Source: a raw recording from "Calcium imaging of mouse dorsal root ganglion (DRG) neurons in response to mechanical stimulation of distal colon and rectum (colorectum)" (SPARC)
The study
The authors remove mouse colorectum with its spinal nerves and T12 to S1 DRGs, keep them alive in 32-34°C Krebs solution, and stimulate the colorectum by distension, mucosal shear and then chemicals while imaging whole ganglia.

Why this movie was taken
It is one of many recordings made to characterise colorectal afferents and map where they lie in the ganglia. This one is a T12 ganglion of a male mouse, 20.8 weeks, zymosan group; the file name indicates mucosal shear (fluid flow along the lining). VGLUT2 sensory neurons express GCaMP6f (brighter when calcium rises); only a small share of a ganglion's neurons serve the colon. Top: widefield fluorescence, reduced in size. Bottom: same field, aligned, each spot's rise over baseline relative to its surroundings (black none, white 4%), lightly smoothed in space and time; it hides field-wide changes, and focus shifts, movement or debris can light it up; rings or crescents are probably dust. 175 frames, 0 to 34.8 s, one kept in 12, so brief events can be missed. Stimulus onset and scale are not recorded; the record's frame rate does not fit this file. It may be uneventful.

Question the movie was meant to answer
Do any neurons in this ganglion change calcium during mucosal shear, and if so which, where and when?

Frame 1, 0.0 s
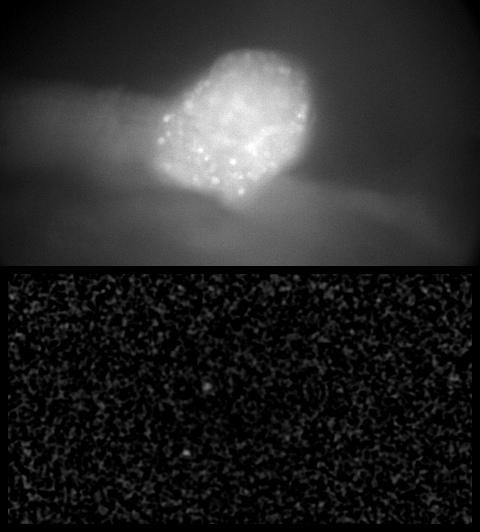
This T12 dorsal root ganglion packs together the cell bodies of sensory neurons. Each has one axon that splits, with one branch running out to peripheral tissue and the other into the spinal cord. The bright oval is the ganglion, and the dimmer bands leaving it are probably its nerve and root. A few of its neurons may innervate the colon. When flow shears the mucosa, mechanically gated channels in their endings should depolarise them, and spikes travelling toward the cord can invade the soma and open voltage-gated calcium channels. GCaMP6f then brightens within a fraction of a second and fades more slowly as calcium is cleared, so a responding soma should flash in place.

At the start most of the ganglion looks quiet. The bright round somata along its margins show high resting GCaMP6f signal, from strong expression, raised calcium or shallow position, and that alone is not activity; blurred light from deeper cells fills the centre. Two compact spots rise weakly above baseline, one inside the ganglion toward its nerve-side flank and one at its lower margin. They could be neurons with calcium already raised, perhaps spontaneously, or a slow baseline drift. With shear onset unrecorded, neither can yet be called a response.

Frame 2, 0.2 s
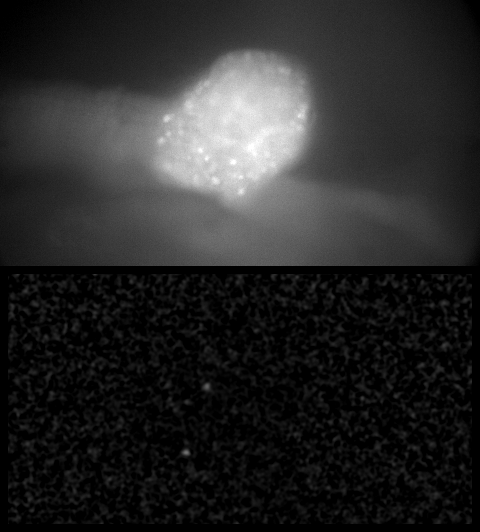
The ganglion has not visibly changed over this fifth of a second: no new soma has fired clearly, and the bright marginal cells keep their resting GCaMP6f signal. The same two spots, one inside the nerve-side flank and one at the lower margin, stay raised in place at about the same weak level while the surrounding speckle drops. That makes random noise a less likely explanation for them. If they are neurons, steady signal over so short a time would fit calcium still being cleared after earlier spikes, or ongoing low-rate firing, since GCaMP6f decays over several hundred milliseconds. A slow baseline drift or a slight focus offset would look the same, and only a later fall or a fresh rise can separate these.

A much fainter spot between them, near the nerve-side edge, barely exceeds the speckle and cannot yet be counted as activity.

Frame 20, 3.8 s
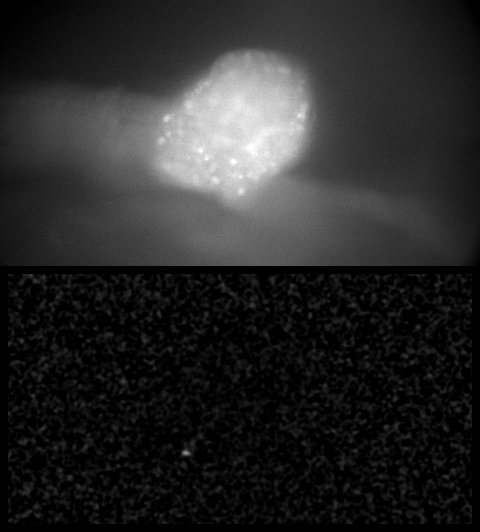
The two candidate neurons now part ways. The one inside the nerve-side flank loses its signal: it is down to about 60% of its starting level by 0.8 s and under half by 1.4 s, then lingers faintly until about 2.6 s and is at the speckle from about 2.8 s. A quick early fall with a slower tail is what GCaMP6f would show as pumps and mitochondria clear calcium after a burst of spikes that ended before or near the start of the recording; a few late spikes could prolong the tail. That makes a calcium transient more likely than slow drift for this cell, although its rise was not recorded and so cannot be tied to shear.

The lower-margin spot stays in place and grows slightly brighter by about 1.6 s, then holds. Calcium left from one brief burst should have faded by now, so ongoing firing or slow calcium handling is likely. The spot is flattened along the ganglion edge, but the tissue stays too still for movement to explain a lift of this size. The faint third spot vanished and was probably noise. No new soma has responded.

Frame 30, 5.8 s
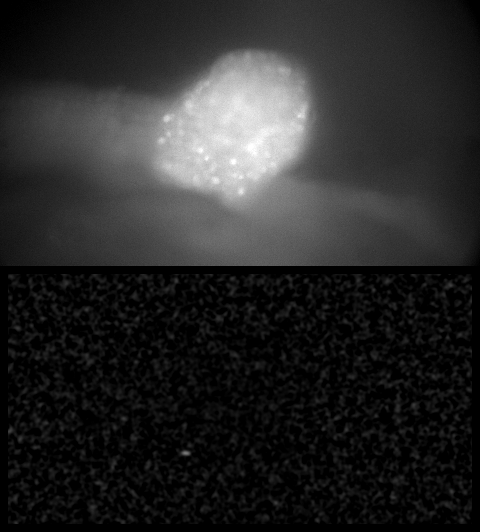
The ganglion stays almost silent, with the lower-margin spot its only site of raised calcium. The spot holds a steady level until about 5.4 s and then loses roughly a quarter of it by 5.8 s, its lowest value so far, so calcium entry may be starting to fall behind clearance. It has now lasted nearly 6 s, whereas the flank cell cleared its signal in under 3 s. Until this drop, calcium entry must have nearly balanced extrusion, probably through sustained low-rate firing, unless the cell clears calcium unusually slowly.

The bright somata and the rest of the margin show no matching change, and the ganglion hardly moves, which argues against shifting or refocusing tissue. The spot is a short flattened strip along the edge, but it is about as long as the flank soma is wide, so a soma partly hidden at the margin would fit.

The flank cell has not fired again, and no other soma has visibly joined, so nothing here yet looks like a shear-evoked response.

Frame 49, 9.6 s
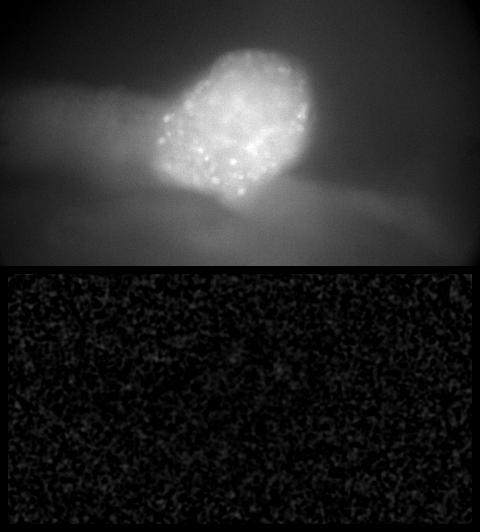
A neuron inside the nerve-side flank fires: its signal is near background at 5.8 s, peaks as a compact round spot at 6.4 s, is close to half by 7.0 s and a third by 7.6 s, and fades into the speckle only at about 9.2 s, with a slight bump near 8.6 s. A rise within about 0.4 s and a fall with a half-time of about 0.7 s fit a short burst of spikes opening voltage-gated calcium channels in the soma, followed by clearance; a few later spikes may have stretched the tail. The position and decay match the flank cell seen earlier, so this is probably the same neuron firing again, which strengthens the reading of its first fade as the tail of a transient. Repeated brief bursts could be spontaneous or a response to shear; without the onset, the movie cannot tell.

The lower-margin signal declines steadily through this interval, to about half by 7.4 s and to nothing by 9.0 s. So gradual a loss, several times slower than the flank cell's, suggests firing that runs down rather than stops at once, or slower clearance. The tissue around it stays still. The faint patches at 9.6 s are diffuse and appear as a broad shadow crosses the nerve, so they are not firing.

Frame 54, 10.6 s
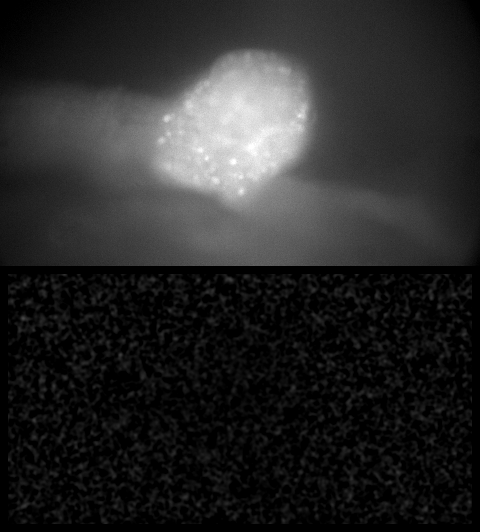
The ganglion is quiet for this second: no soma rises clearly above the speckle, and the bright marginal cells keep their resting GCaMP6f signal. The faint patches seen at 9.6 s are lost by about 10.0 s without ever gathering into a round, soma-sized spot, and the shadow that lay over the nerve has thinned by then too. They were probably contrast around drifting debris rather than neurons firing.

The flank neuron is at or very near baseline after clearing its last calcium load, so any firing it does now is too sparse to raise somatic calcium detectably. The lower-margin signal has not returned either; since the tissue around it has kept still, its fade was more likely a neuron falling silent than the edge settling. If shear is flowing now, it is not driving detectable calcium entry in any visible soma. That would be unsurprising where few cells serve the colon, but single spikes or deep cells could escape detection.

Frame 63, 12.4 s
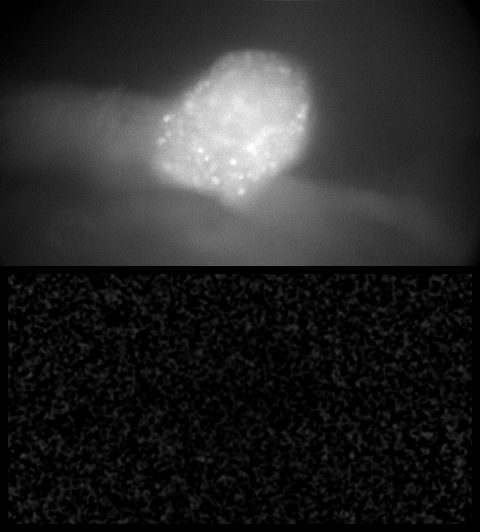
The ganglion stays silent through these 1.8 s: no soma lifts its GCaMP6f signal above the speckle, and the faint flecks that appear change place from one moment to the next, as noise does and a calcium transient in a fixed cell body would not. The marginal somata keep their resting brightness and position, so the tissue is also holding still and in focus.

The flank neuron has now been at baseline for about 3 s since the tail of its last transient faded. The earlier gap, between the end of its first fade and its second rise, was also about 3 s, so another burst soon would hint at slow repetitive firing, but two events are too few to call a rhythm. The lower-margin signal remains absent. Any shear now acting on the mucosa is not producing sustained, detectable firing in the visible T12 somata, though isolated spikes could still pass unseen.

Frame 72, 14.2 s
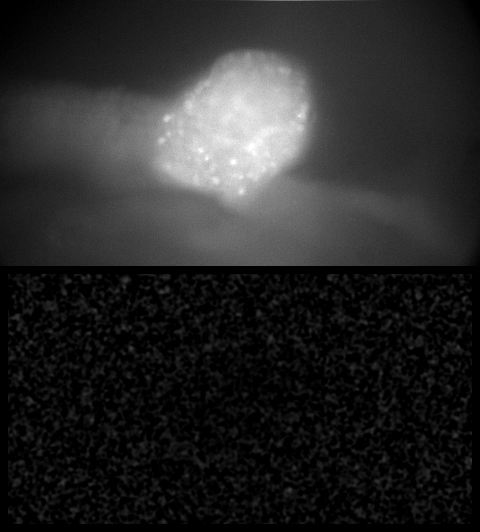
The ganglion remains at rest: no soma clearly raises its GCaMP6f signal above the speckle between 12.4 and 14.2 s, and no fleck stays in one place long enough to be a calcium transient. The bright marginal somata keep their resting signal, so their brightness still reflects expression, resting calcium or depth rather than new firing.

The flank neuron has now stayed at baseline for about 5 s, longer than the roughly 3 s between the end of its first fade and its second rise. That weakens the idea of a regular slow rhythm and fits irregular spontaneous bursts better, or a brief drive that has since ended. The lower-margin signal has not clearly returned; the hint of a lift there in the last fifth of a second is still within the speckle. If shear is on, the visible neurons are either not colonic shear afferents, have adapted, or are firing too sparsely to load the soma with detectable calcium; this silence alone cannot choose between them.

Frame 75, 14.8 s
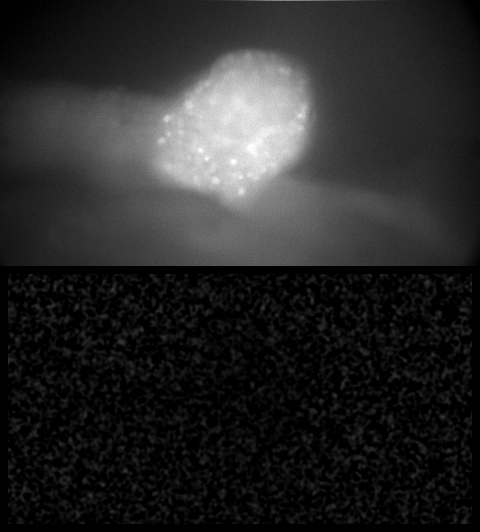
The ganglion barely changes over this 0.6 s. The flank neuron stays at baseline and no other soma raises its GCaMP6f signal, but the lower-margin site may be stirring: it sits very slightly above its earlier quiet level throughout. A few spikes would raise somatic calcium about this little, yet so weak a lift remains close to the speckle and is only a candidate. The speckle itself reshuffles from moment to moment and is fainter over the ganglion than over the dark bath, because bright tissue gives proportionally less noise. A transient the size of the flank neuron's last one would therefore stand out here, so the visible somata are probably not firing bursts of that kind.

This does not exclude single spikes, which may raise somatic calcium too little to detect, or activity in deep cells, whose light is blurred. A slow rise shared by the whole ganglion would also be hidden. The interval adds no evidence for a shear response.

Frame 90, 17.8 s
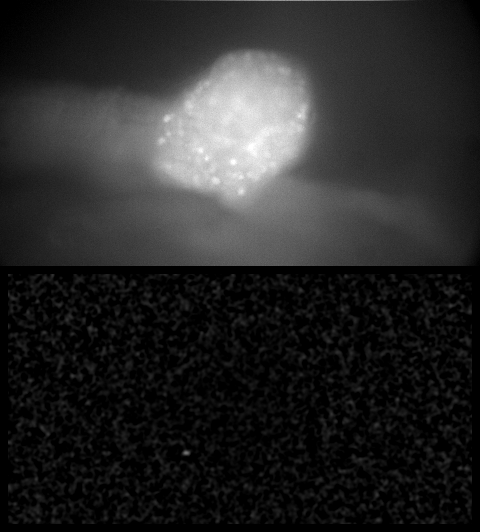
A neuron at the ganglion's lower margin probably starts firing again. Its GCaMP6f signal is barely raised at 14.8 s, climbs steeply from 15.0 s and peaks at 15.8 s, then sinks to about 40% of that peak by 17.4 s and rebounds to about three quarters by 17.8 s. The site is the one that stayed raised early in the recording and faded by about 9 s, and this time its onset is recorded. A steep rise within about 0.8 s fits spikes opening calcium channels in the soma. The dip and rebound suggest that firing slackened, letting clearance gain, and then picked up again as a second volley before the cell had recovered.

The quick onset, the rebound and the compact fixed spot favour a neuron over tissue settling, and the neighbouring somata and margin do not move or change with it. The flank neuron stays silent, so the two sites do not share this drive. Shear could have started it, but so could spontaneous firing, since the same site was active earlier.

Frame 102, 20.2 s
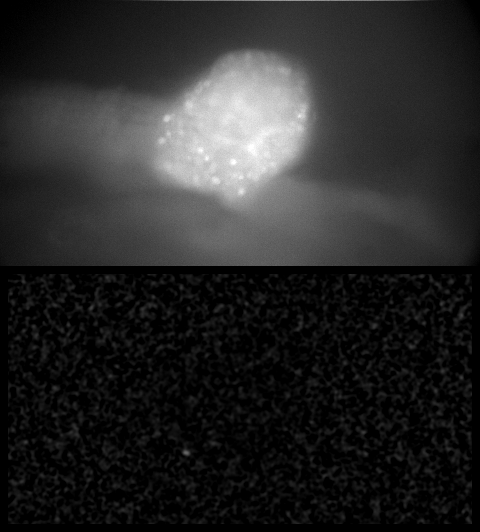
The lower-margin neuron, as this site probably is, keeps its calcium high. After its rebound the GCaMP6f signal stays raised in place from 17.8 s, wavers, reaches its highest near 19.3 s, almost the level of the first peak, and then slips by about a quarter by 20.0-20.2 s. About 5 s have passed since its steep rise, far longer than the flank cell needed to lose most of a burst, so calcium entry is probably being renewed by continued firing whose rate rises and falls. The early signal here also lasted many seconds, so this site tends towards long episodes where the flank cell makes brief ones.

A sustained discharge could come from a slowly adapting ending under steady shear, but also from spontaneous activity. A tissue edge that had shifted and stayed there should give a flat plateau, not these swings, and the surrounding margin has not moved. No other soma joins, and the flank neuron stays at baseline, so any drive remains confined to this one site.

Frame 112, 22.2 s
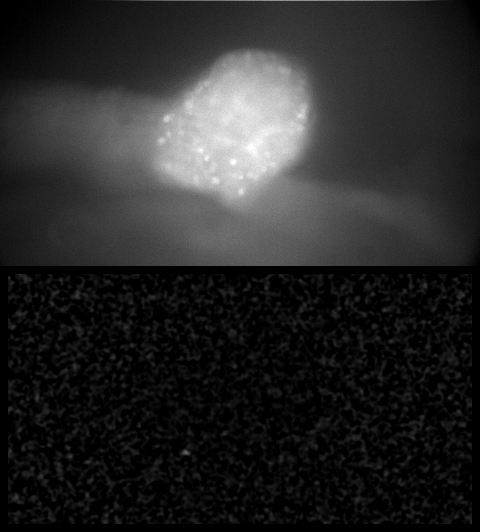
The lower-margin site, probably a neuron, keeps its calcium raised at a somewhat lower level. Its GCaMP6f signal stays in the same place from 20.2 to 22.2 s at about four fifths of its average over the previous two seconds, so the dimming near 20 s was a real step down, after which entry and extrusion are again nearly balanced. The episode has lasted about 7 s. If this is a neuron, slower but continuing firing fits better than clearance of one initial burst, since that would keep declining.

In the ganglion's upper end, near its margin, a second site lifts very faintly from about 20.2 s and stays just above the speckle. No single moment is convincing, but the signal stays in one place for two seconds, as sparse firing in one soma would and shifting noise would not. It is only a candidate neuron. The flank neuron remains at baseline. Two weakly overlapping sites do not show a shared, shear-driven response while the stimulus onset is unknown.

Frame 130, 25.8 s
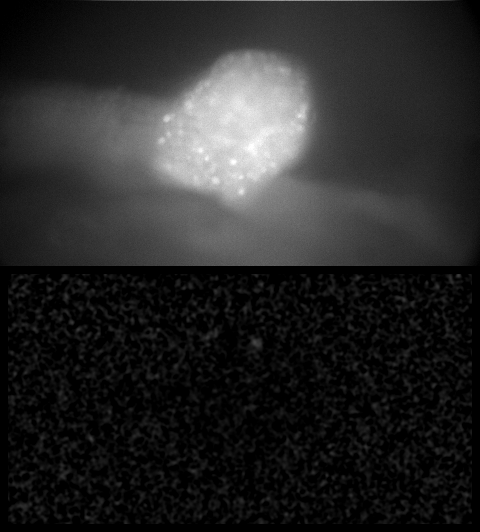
The lower-margin site ends its long episode. Its GCaMP6f signal is still clear at 23.0 s, half of that by 23.4 s, and back to baseline by about 24.6 s. More than 8 s of raised calcium followed by a fall of about 1.5 s fits a neuron that slows or stops firing and clears its calcium at about the flank cell's pace. That argues against unusually slow calcium handling and supports sustained firing. The first episode lasted about 9 s, so this may be a cell that fires in long bouts.

The faint site near the upper-end margin brightens to a small peak at 22.6 s and is lost by about 23.8 s, a weak transient of the kind a few spikes could cause.

A new site then appears inside the upper end, just starting at 25.6 s and plain at 25.8 s, deeper in the ganglion than the faint marginal one. It is rounder and more diffuse than the lower-margin strip, as a deeper, blurred soma beginning to fire would be. So short an appearance makes it only a candidate. With shear onset unknown, it cannot yet be called a response.

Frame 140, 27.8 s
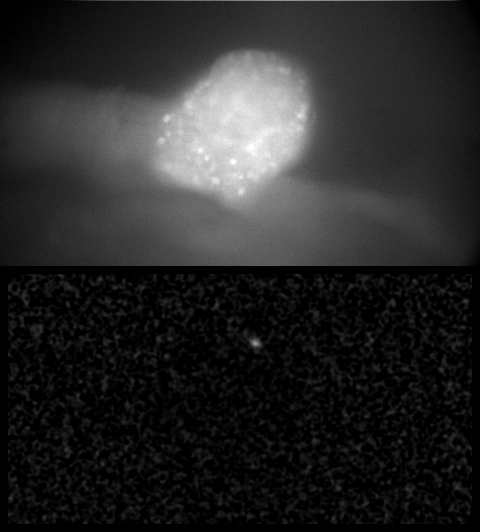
A neuron inside the ganglion's upper end is now firing, which confirms the candidate seen at 25.8 s. Its GCaMP6f signal stays in one place throughout, holding at about half its later maximum until 26.4 s and dipping to a third at 26.6-26.8 s. It then climbs in steps from 27.0 s to its strongest at 27.8 s. A single burst would peak quickly and then decay, so this course suggests a few early spikes followed by a stronger or faster volley, whose calcium entry outpaces clearance. The signal has also become compact, like one soma, so the earlier suggestion of a deep, blurred cell is weaker; the first appearance may have looked diffuse because it was faint.

The fainter site nearer the upper-end margin may flicker up again around 27.0 s, as the main cell's second climb begins, but it barely leaves the speckle. The bright somata keep their positions, and the main site lies inside the ganglion, so movement is an unlikely cause. The flank and lower-margin sites stay at baseline, so the drive is not shared across the ganglion. Shear could be recruiting this cell, but spontaneous firing remains equally possible without the onset.

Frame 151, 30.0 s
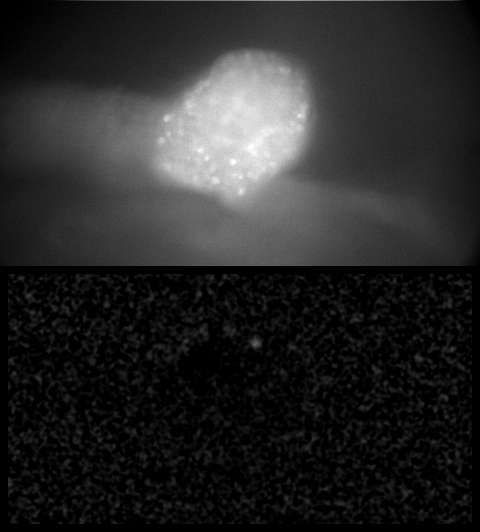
The neuron in the ganglion's upper end keeps its calcium raised for another 2 s while slowly losing it. Its GCaMP6f signal is strongest near 27.8-28.0 s, eases to about four fifths by 29.8 s and to two thirds, still compact and in place, at 30.0 s. The flank cell had lost about two thirds of its signal 1.2 s after its peak, so this much slower decline suggests that the upper cell still fires, probably at a falling rate. A larger calcium load that takes longer to clear would look similar. A declining discharge could reflect an ending adapting to shear, or a spontaneous burst running down.

At 30.0 s a broad dark patch opens on the nerve-side flank, with faint brightening along the nearby upper edge. Neurons losing calcium would not darken so wide an area at once, and the ganglion itself has not moved, so something drifting through the light path is most likely, and the last dimming of the upper cell may be partly optical. The flank and lower-margin sites remain silent.

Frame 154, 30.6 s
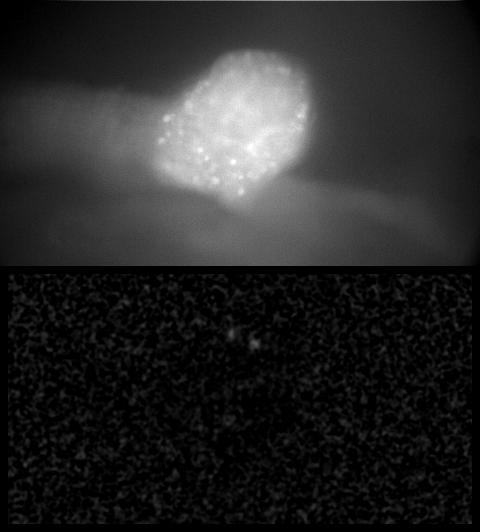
A second neuron in the ganglion's upper end fires more strongly, beside the one already active and closer to the margin. This is the site that lifted faintly near 22.6 s. It is only a faint patch at 30.0-30.2 s, then gathers into a compact spot at 30.4 s that holds at 30.6 s, fast enough for spikes opening calcium channels in the soma. Because signal is judged against its surroundings, the dark patch nearby could have exaggerated the rise, but the spot outlasts it, and activity at the same place before any shadow supports a real neuron.

The dark patch is deepest on the nerve-side flank at 30.2 s, lies on the opposite flank at 30.4 s and has gone by 30.6 s. A patch that travels across the ganglion this fast is debris drifting over the tissue, not neurons losing calcium.

The first upper cell stays raised without brightening again once the shadow has passed, so its decline was probably real and some firing may continue. Two neighbours active together could share a shear-driven input, but coincidence remains possible.

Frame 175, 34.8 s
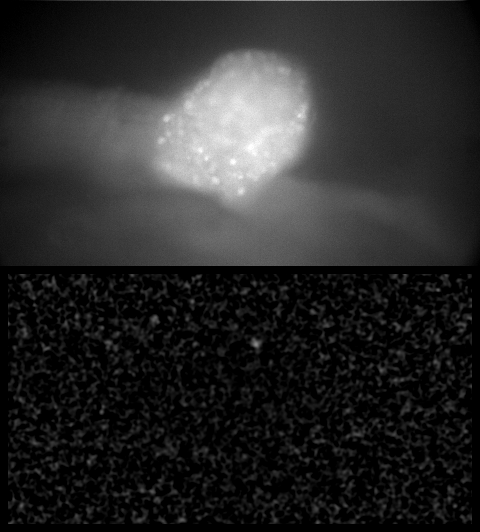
A neuron not seen active before fires in the nerve-side flank: a compact spot is only faint at 30.6 s, peaks at 31.0-31.2 s, holds at about three quarters until 32.2 s and drops to a quarter or so by 32.6-32.8 s, with a weak tail. It lies nearer the nerve than the flank cell, about four soma-widths away, while the flank cell itself stays at baseline, so this is a different cell and the flank cell has been quiet since its 6.4 s burst. A quick rise with a short plateau fits about a second of spiking that keeps renewing somatic calcium before clearance wins. The shadow had passed before the rise, so it did not create it.

The second upper cell, near the margin, fades from about 31.2 s and is gone by about 33.0 s. Its neighbour dips to a third of its maximum near 31.4 s, recovers by 32.6 s and stays raised to the end. After about 9 s, renewed firing explains this better than slow clearance. The last frame is noisier everywhere, so its apparent brightening and new flecks are unreliable.

The movie therefore shows four likely active neurons plus the lower-margin site, probably a fifth. Three overlapped around 31-32 s, but without shear timing, a shared stimulus cannot be separated from coincident spontaneous firing.

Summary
Dorsal root ganglion neurons carry signals from peripheral tissue to the spinal cord. Spikes that invade the soma open calcium channels, GCaMP6f brightens, and pumps and mitochondria then clear the calcium. Most visible neurons in this T12 ganglion stayed at baseline throughout, and the bright marginal somata kept a steady resting signal.

Five sites were active in different ways. A neuron inside the nerve-side flank cleared an earlier calcium load by about 2.8 s and fired a burst that peaked at 6.4 s and faded by about 9 s. A lower-margin site, probably a neuron, was raised from 0 s, declined from 5.4 to 9 s, and was raised again from 15 to about 24 s, with a dip at 17.4 s. A neuron in the upper end began at 25.6 s, peaked near 27.8 s, dipped near 31.4 s and was still raised at the end. A neighbour nearer the margin lifted faintly from 20.2 to 23.8 s and more strongly from about 30 to 33 s. A separate neuron closer to the nerve fired from 30.8 to about 32.6 s.

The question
The movie answers this partly. Four neurons changed calcium: the flank cell (falling from 0 s; burst at 6.4 s), the upper cell (25.6 s to the end), its marginal neighbour (weakly near 22.6 s; 30 to 33 s) and the nerve-side cell (30.8 to 32.6 s). The lower-margin site is probably a fifth: its spot is flattened, but the ganglion hardly moved and nearby margin did not change with it. The frames at 10.6 and 12.4 s show the ganglion between events.

Whether shear caused any of this is not answered. Its onset is unrecorded, two sites were already raised at 0 s, and most acted at different times. Spontaneous firing, or input from non-colonic tissue, fits equally well.

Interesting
1. The flank cell was also the strongest site in a recording of the same ganglion and focus labelled as probable distension, where the other four sites showed no clear activity. In lumbosacral ganglia, muscular-mucosal afferents answer both distension and shear, and mucosal afferents shear only (PMC6513768). These cells could follow that division, but spontaneous firing could too. Confidence is low. Repeated, timed stimuli would test it.

2. Some activity probably arises without a new stimulus: the flank cell's first load was already clearing at 0 s, and the lower-margin site made two long bouts. Zymosan sensitisation is one guess, dissection injury another; after chemically induced colitis, mouse S1 ganglion neurons fire more spontaneously (PMC4602093). Confidence is low. Long unstimulated recordings from zymosan and control ganglia, then with the nerve cut or blocked with lidocaine, would separate ending-driven from soma-driven firing.

3. Three neurons, two of them upper-end neighbours, were raised together around 31 to 32 s. They could share a stimulus, or the neighbours could be coupled through satellite glia, as reported more strongly after injury or inflammation (PMC9916822), but one overlap may be chance. Confidence is low. Repeated trials, colonic retrograde tracing and gap-junction blockers would test this.

